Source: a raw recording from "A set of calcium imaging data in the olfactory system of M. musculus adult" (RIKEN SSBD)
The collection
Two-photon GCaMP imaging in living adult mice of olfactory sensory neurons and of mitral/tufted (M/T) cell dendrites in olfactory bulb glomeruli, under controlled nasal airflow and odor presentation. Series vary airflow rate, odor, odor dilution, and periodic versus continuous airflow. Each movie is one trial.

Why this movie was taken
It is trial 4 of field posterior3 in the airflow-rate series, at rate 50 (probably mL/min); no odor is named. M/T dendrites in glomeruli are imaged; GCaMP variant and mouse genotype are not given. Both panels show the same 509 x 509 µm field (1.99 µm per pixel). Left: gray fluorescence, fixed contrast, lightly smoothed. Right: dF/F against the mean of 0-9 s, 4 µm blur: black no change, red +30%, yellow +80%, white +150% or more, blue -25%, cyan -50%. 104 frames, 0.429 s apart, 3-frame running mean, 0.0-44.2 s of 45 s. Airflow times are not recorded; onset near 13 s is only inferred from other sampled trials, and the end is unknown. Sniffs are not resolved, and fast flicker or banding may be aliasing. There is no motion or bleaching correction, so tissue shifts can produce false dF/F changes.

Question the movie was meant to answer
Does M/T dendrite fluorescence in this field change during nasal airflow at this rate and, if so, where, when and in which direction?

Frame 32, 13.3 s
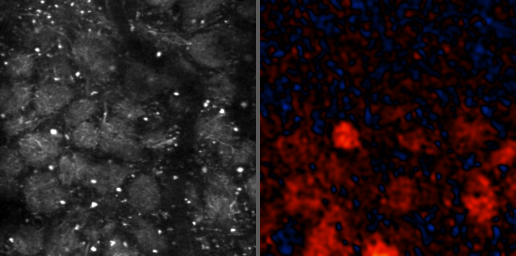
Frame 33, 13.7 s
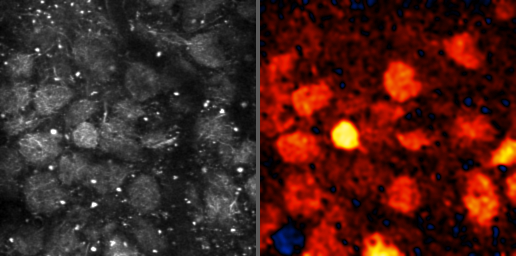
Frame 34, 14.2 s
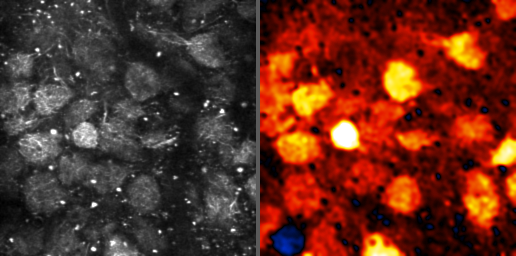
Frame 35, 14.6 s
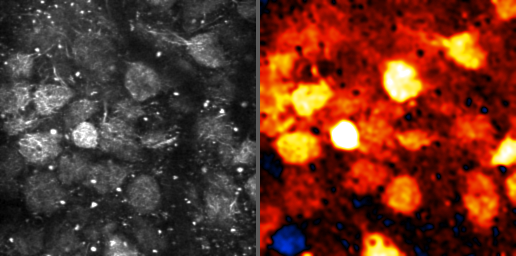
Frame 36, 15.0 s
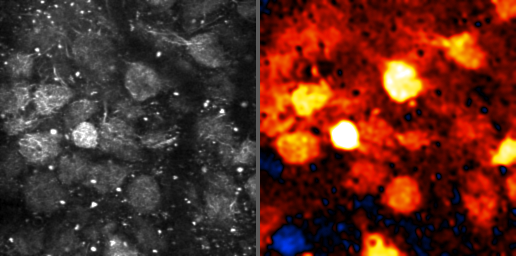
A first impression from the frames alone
One glomerulus falls from the onset with no preceding rise and stays low for over ten seconds. Seen: this tuft is about 7% down at 13.7 s, and seems faintly low already at 13.3 s, while its neighbours jump up. It reaches 15-20% down, holds there, and is back near its mean by 25.7-26.2 s. Its outline stays fixed and its neighbours have the opposite sign, so tissue shift is unlikely. Inference: because the surrounding dendritic haze rises at the same time, out-of-focus light probably masks part of the early drop, so the true fall may be faster and deeper than the gradual decline suggests. With no visible excitation at this frame rate, either its sensory input stopped almost at once or inhibition arrived nearly as fast as excitation elsewhere. Suppressed glomeruli are known from odor responses; one during airflow with no odor named is worth testing.

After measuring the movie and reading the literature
One smell-relay unit goes quiet during nasal airflow
In one trial, when air apparently starts to flow through the mouse's nose, 17 of 19 sampled patches of output-neuron dendrites brighten, but one dims with no visible brightening first and stays unusually steady for about ten seconds, which suggests that its ongoing activity was switched off.

What cannot be tested comes first. No other movie was offered, so repetition is unknown. Stimulus times, a calcium-independent channel and input imaging are missing, so airflow as cause, and any mechanism, are inferred.

The dimming itself is real. Of 19 sampled patches, one falls with no rise, 17 rise by at least 23% and one barely changes. The falling tuft goes from +0.4% at frame 31 to -23.7% at frame 36 and holds near -26% until about 25 s. Its 3-frame fall exceeds all 55 comparison falls outside the event. Tissue motion is too small to explain it, and the drop follows the tuft's outline.

The signal also becomes steadier than in any of the tuft's baseline or late windows, with the lowest variance ratio of 19 patches, 0.18. The fall fits a single decay of 0.77 s, within the range of five quickly decaying excited tufts, though tuft A is far slower. A spontaneously active tuft that stops firing while calcium clears explains these facts.

Several measurements limit this. The first raw-frame value, -17%, is within noise: 5 of 58 null steps are as low. Fluctuation also drops in 14 of the other 18 patches, and late undershoot is common. The overshoot to +19% at 27 s coincides with a field-wide rise and, after surround subtraction, is no larger than later fluctuations, so I do not count it as a rebound. A small transient shorter than a frame is disfavored but not excluded.

Processing: the 3-frame mean smears the onset and could hide a small rise, but cannot create ten seconds of low signal. Black level changes the size, -16 to -32%, not the sign. Haze from the bright surround probably masks some early fall, by an unknown amount.

Lost excitation and inhibition remain about equally likely. Glutamate imaging elsewhere often pairs suppressed M/T calcium with reduced glutamate, but under anesthesia calcium suppression was the more frequent (PMC8059884). Suppression that survives GABA-B block but not glutamate-receptor block leaves circuit inhibition open (PMC8578712).

The nearest paper opened, PMC6597857, already reports clean-air suppression in 21 of 231 superficial tufted cells. What is left as new is one whole tuft held low through a long epoch. The probable source, Iwata et al. 2017, could not be read. The decisive test is the same field's other trials and airflow rates.

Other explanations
1. Loss of excitatory drive (sensory neurons suppressed by air, or a background odorant washed out), about 40%. For: no visible rise; fall compatible with passive decay; in other mice suppressed M/T calcium very rarely occurs with excitatory glutamate signals and often with reduced glutamate (PMC8059884). Against: the same paper detects suppression in calcium more often than in glutamate under anesthesia (72 against 27 of 3,840 pairs); odor data; no input imaging here.
2. Interglomerular inhibition, about 40%. For: 17 of 19 patches are excited at onset, including N about 80 um away; suppressed odor responses persist under GABA-B block and vanish under APV+NBQX (PMC8578712). Against: the low phase outlasts excitation in most tufts by about 8 s, though a few stay active.
3. Brief excitation followed by undershoot, hidden by 0.43 s sampling, about 10%. For: late undershoot occurs in many tufts; a small transient is not excluded. Against: moderate transients are excluded under the simulated kinetics.
4. Focus shift, blood absorption or pH, about 7%. For: no calcium-independent channel; global signal about -5% late; one punctum drifts down. Against: tuft shape, two stable puncta, fluctuation loss.
5. Display, offset or averaging, about 3%: alters size and smears onset, but gives neither the sign nor ten seconds of low signal.

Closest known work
Nearest opened: PMC6597857, inhalation-linked activity with artificial inhalation. Clean-air inhalation alone suppressed 21 of 231 superficial tufted cells and 2 of 89 mitral cells in GCaMP6f. Same: odor-free suppression in tufted/mitral cells. Left as new: a whole tuft held low for about ten seconds, without visible prior excitation, in one trial.
PMC8059884 (opened): occasional glutamate decreases on inhalation, ascribed to clean air entering the nose; suppressed M/T calcium compared with glutamate. Differs: odor series.
PMC8578712 (opened): pharmacology of suppressed M/T glomeruli; odor-evoked.
PMC11908152 (opened): suppressed M/T glomeruli, depth correlated with excitation elsewhere; odor in constant airflow.
PMC3027679 (opened): rat M/T units under controlled deodorized airflow, including suppressive respiration-locked patterns; not glomerular images.
PMC13116878 (opened): stable glomerulus-specific basal activity, partly airflow-driven, which could allow graded decreases.
PMC7378796 (opened): inhalation-linked hyperpolarization in putative tufted cells.
PMC12506969 (opened): airflow discrimination and bulb interneurons; no matching suppression in the passages read.
PMC6596515 (airflow patterns, Wu et al. 2017): tried, not in the open collection.

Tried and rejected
Rebound as evidence: withdrawn, since it is 12.3% against late peaks of 11.7% after full surround subtraction. First-raw-frame fall: withdrawn, since 5 of 58 null steps are as low. Loss of fluctuation as unique: rejected, since 14 of the other 18 patches also decrease. Unique late suppression: rejected, since other tufts also fall 10-22% after excitation. Motion as cause: too small. ROI choice: five placements agree. Hidden moderate transient: rejected by simulation with assumed kinetics; small ones remain. Lowest-pixel null: uninformative because dim pixels dominated; replaced by bright-patch grids. Row-by-row onset: lower rows rise first in raw frame 33, consistent with top-to-bottom scanning, but glomerular differences confound it and scan direction is assumed.

